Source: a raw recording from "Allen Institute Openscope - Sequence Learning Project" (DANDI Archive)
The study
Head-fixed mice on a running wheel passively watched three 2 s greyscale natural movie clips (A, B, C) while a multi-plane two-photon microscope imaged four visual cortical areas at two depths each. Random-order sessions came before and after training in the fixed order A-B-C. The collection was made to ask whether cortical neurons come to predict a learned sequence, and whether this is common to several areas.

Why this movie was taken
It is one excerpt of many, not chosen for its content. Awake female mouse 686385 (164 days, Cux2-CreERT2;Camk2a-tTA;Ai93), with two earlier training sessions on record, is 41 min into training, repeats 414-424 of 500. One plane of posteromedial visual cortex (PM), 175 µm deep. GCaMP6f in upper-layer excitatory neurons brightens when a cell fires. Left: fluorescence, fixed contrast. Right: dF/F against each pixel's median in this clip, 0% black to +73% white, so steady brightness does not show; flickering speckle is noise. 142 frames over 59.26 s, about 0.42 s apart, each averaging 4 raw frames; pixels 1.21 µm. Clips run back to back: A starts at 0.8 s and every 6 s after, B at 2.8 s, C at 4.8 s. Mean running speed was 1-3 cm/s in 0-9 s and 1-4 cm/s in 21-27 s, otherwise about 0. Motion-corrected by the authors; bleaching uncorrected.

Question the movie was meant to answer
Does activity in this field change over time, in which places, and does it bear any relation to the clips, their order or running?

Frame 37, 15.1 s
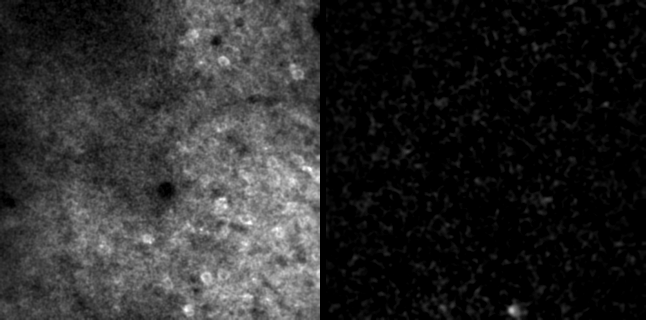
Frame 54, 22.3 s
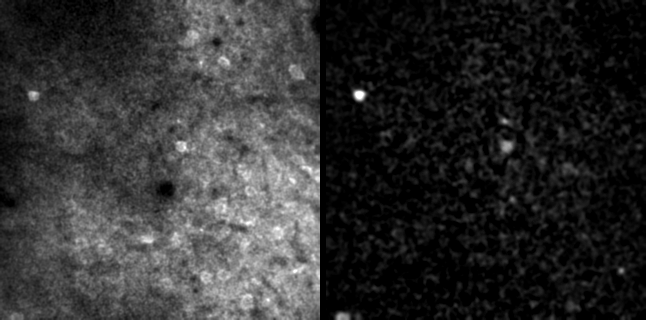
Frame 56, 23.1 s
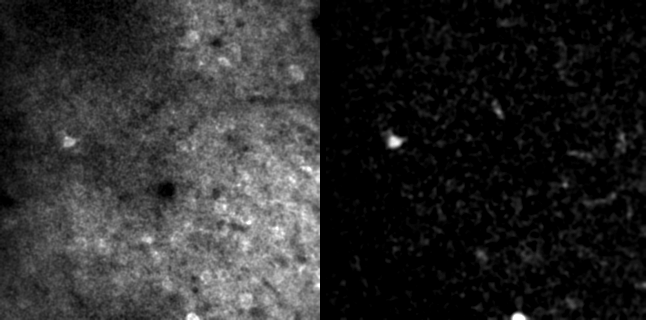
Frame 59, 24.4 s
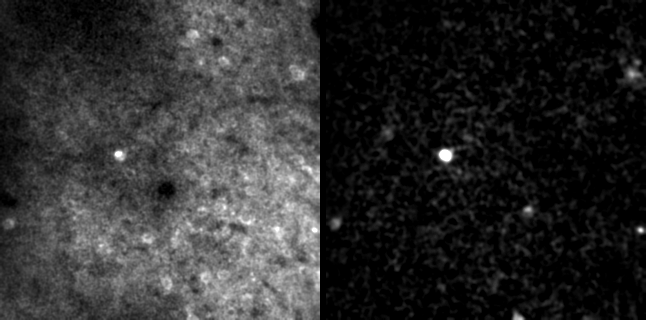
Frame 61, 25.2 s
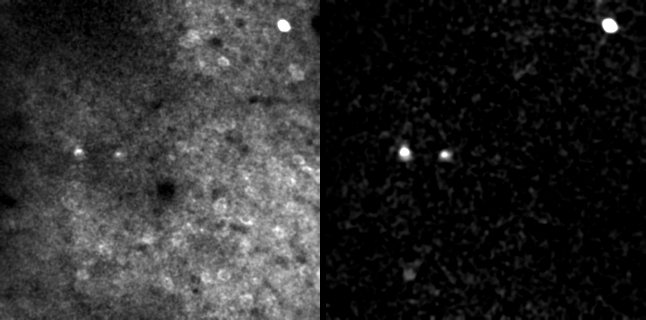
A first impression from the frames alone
Mid-to-late B may recruit a shared pool whose members take part in different repeats. Seen: near 0.8-1.5 s into B, combinations change. Far-left plus lower-right plus weak above-vessel cell at 21.9 s; upper-field then far-left at 27.7-28.2 s; low-field plus lower-right at 33.6 s; above-vessel plus a left-edge cell at 39.9 s; upper-field plus low-field at 51.7 s. Several members recur at about the same B phase. Inference: B may be represented by probabilistic participation within a stable pool, unlike the near-deterministic late-C and early-A cells. The notes treated most of these as unrelated cells. Chance recurrence among many cells is a serious alternative.

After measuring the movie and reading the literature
Unreliable but clip-timed cells during movie B
A few visual-cortex cells fire about one second into movie clip B on only some repeats, and the two clearest did so at the same moment three days earlier; whether such cells skip repeats independently or partly together cannot be settled from ten repeats.

What cannot be settled comes first. Ten repeats of 500, with no pupil or gaze record, cannot show whether these cells act independently: a true shared correlation of 0.1 would be detected only 30% of the time. No mechanism was tested.

The first reader saw scattered cells lighting up about a second into clip B, in changing combinations, and suggested a shared pool with probabilistic participation. The cells are there. Far-left fires on 4 of 10 B repeats, lower-right on 6, upper-field and low-field on 3 each, above-vessel on 2 and left-edge on 1. Several co-activations were missed. Motion, frame repeats and saturation do not explain them.

Chance recurrence can be set aside for the main cells. Of 111 active ROIs, 43 lock to the six-second cycle at p<0.01, against 0-3 at clearly wrong periods. After neuropil subtraction 4 of the 6 named cells still lock; above-vessel and left-edge do not. The same field is recognisable in two other sessions. Three days earlier far-left and lower-right fired repeatedly at the same B moment. In random order four days later far-left still preferred B, after C or grey, so learned order is not required for that cell. Across cells chosen here, 8 of 13 and 6 of 11 preferred B in the other sessions, against 18 of 94 and 16 of 84 other ROIs. Upper-field and low-field made no large B events there.

The reader's contrast between B and the near-deterministic A and C cells holds for the best cells in this movie, and raw reliability is lower in B than A (p=0.002). It fails after neuropil subtraction (p=0.11), against C, and in the other three fixed-order movies, where B cells reach 0.78-0.89.

Coordination is mixed. Here B participation matches independence. In the earlier session B cells co-vary weakly (rho about 0.12). I first attributed that to shared gain, but with neuropil subtraction it survives regression and distant pairs, though it is marginal once 12 pools are counted. In one other mouse, which ran heavily, all three clips co-vary; in another B does not.

The best account is therefore familiar: sparse cells with a fixed clip moment and fluctuating success. Its nearest relative is V1 episodic activity, stable in time and variable in rate (PMC8397750), with variable sparse subsets for natural images (PMC7018721) and movie-fields in AM-PM (PMC10619982). I found no paper from this dataset.

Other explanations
1. Chance recurrence. Against: wrong-period control, 8 of 13 and 6 of 11 cells B-preferring in two other sessions. Rejected for far-left and lower-right (<0.02); open for left-edge (1 event) and above-vessel (2 events; though p=0.004 and 0.013 for B in the two other sessions).
2. A partly coordinated B group. For: 16015134 B pool rho 0.11-0.14 (p 0.003-0.009), surviving gain regression, pairs >100 px apart (p=0.008), and dropping any cell (0.09-0.14) or repeat (0.06-0.14), while A does not co-vary there (-0.03); far-left and lower-right tend to co-fire (p=0.06). Against: absent in the main movie; 1 of 11 other pools matches poorly: in 16015070 A, B and C all co-vary (0.28-0.42; that mouse runs heavily), in 16015466 B does not (0.033, p=0.13); with stricter membership p=0.03, and 0.13 for pairs >60 px; 12 pools were tested, so corrected p is about 0.04-0.06. Probability 0.18.
3. B uniquely probabilistic. For: in the main movie no B cell exceeds 0.56 of repeats while 2 A and 1 C cells reach 1.0; raw reliability is lower in B than A (p=0.002; 12 B, 8 A cells). Against: not significant after neuropil subtraction (p=0.11), B equals C (p=0.8-1.0), B does not differ in the other three movies (p>=0.13), and B cells reach 0.89, 0.89 and 0.78 there. Probability 0.07.
4. Running: B at 2.8 s (running) is nearly empty of these cells, B at 21.9 s (running) is active. Not decisive.
5. Artefact: neuropil inflates raw B preference, since 53 of 94 other ROIs also pass raw in 16015134 but 18 after subtraction. It does not explain the four main cells' locking. <0.03.

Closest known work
Nearest: PMC8397750 (opened by passages): V1 natural-movie responses are sparse episodes, stable in time, with variable rate across trials and more across weeks, and shared episodes across neurons. Left as new here: only the setting (PM, 2 s clips in a trained order) and per-repeat participation of named cells.
PMC8397766 (opened by passages): V1 movie responses, split-half reliability skewed across cells, drift across sessions.
PMC7018721 (opened by passages): few V1 cells respond to each natural image, patterns vary across trials while a few cells are reliable; static images, V1.
PMC10619982 (opened by passages): movie-fields in 97% of LGN, V1 and AM-PM neurons; covers PM, Allen Brain Observatory data, much longer movie.
PMC8114876 (opened by passages): some cells in Allen two-photon data respond with large amplitude on only some trials; gratings, includes PM.
PMC8967903, PMC9481246 (abstracts only): running and behavioural state modulate responses.

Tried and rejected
Wrong-period control. Count variance against shuffles. Far-left with lower-right co-firing (p=0.06, not established). Neuropil subtraction. A/B/C reliability in four movies. Gain regression: raw 32-ROI pool lost its co-variation, but the neuropil-subtracted pool did not, so my earlier conclusion that shared gain explains it is withdrawn. Baseline for B preference among other ROIs, power simulation, distance and drop-one tests.
Limits: p-values for B preference in the main movie are circular because cells were chosen there, so only the other sessions count. ROIs are local peaks and can include neighbours' neuropil. The z>5 threshold is arbitrary. Excerpting: about 10 of 500 repeats; averaging four raw frames (0.42 s) and spatial smoothing blur timing by about one frame and hide small events, so some "skipped" repeats may be sub-threshold; neither can create B locking. The single 175 µm plane also excludes cells out of focus.

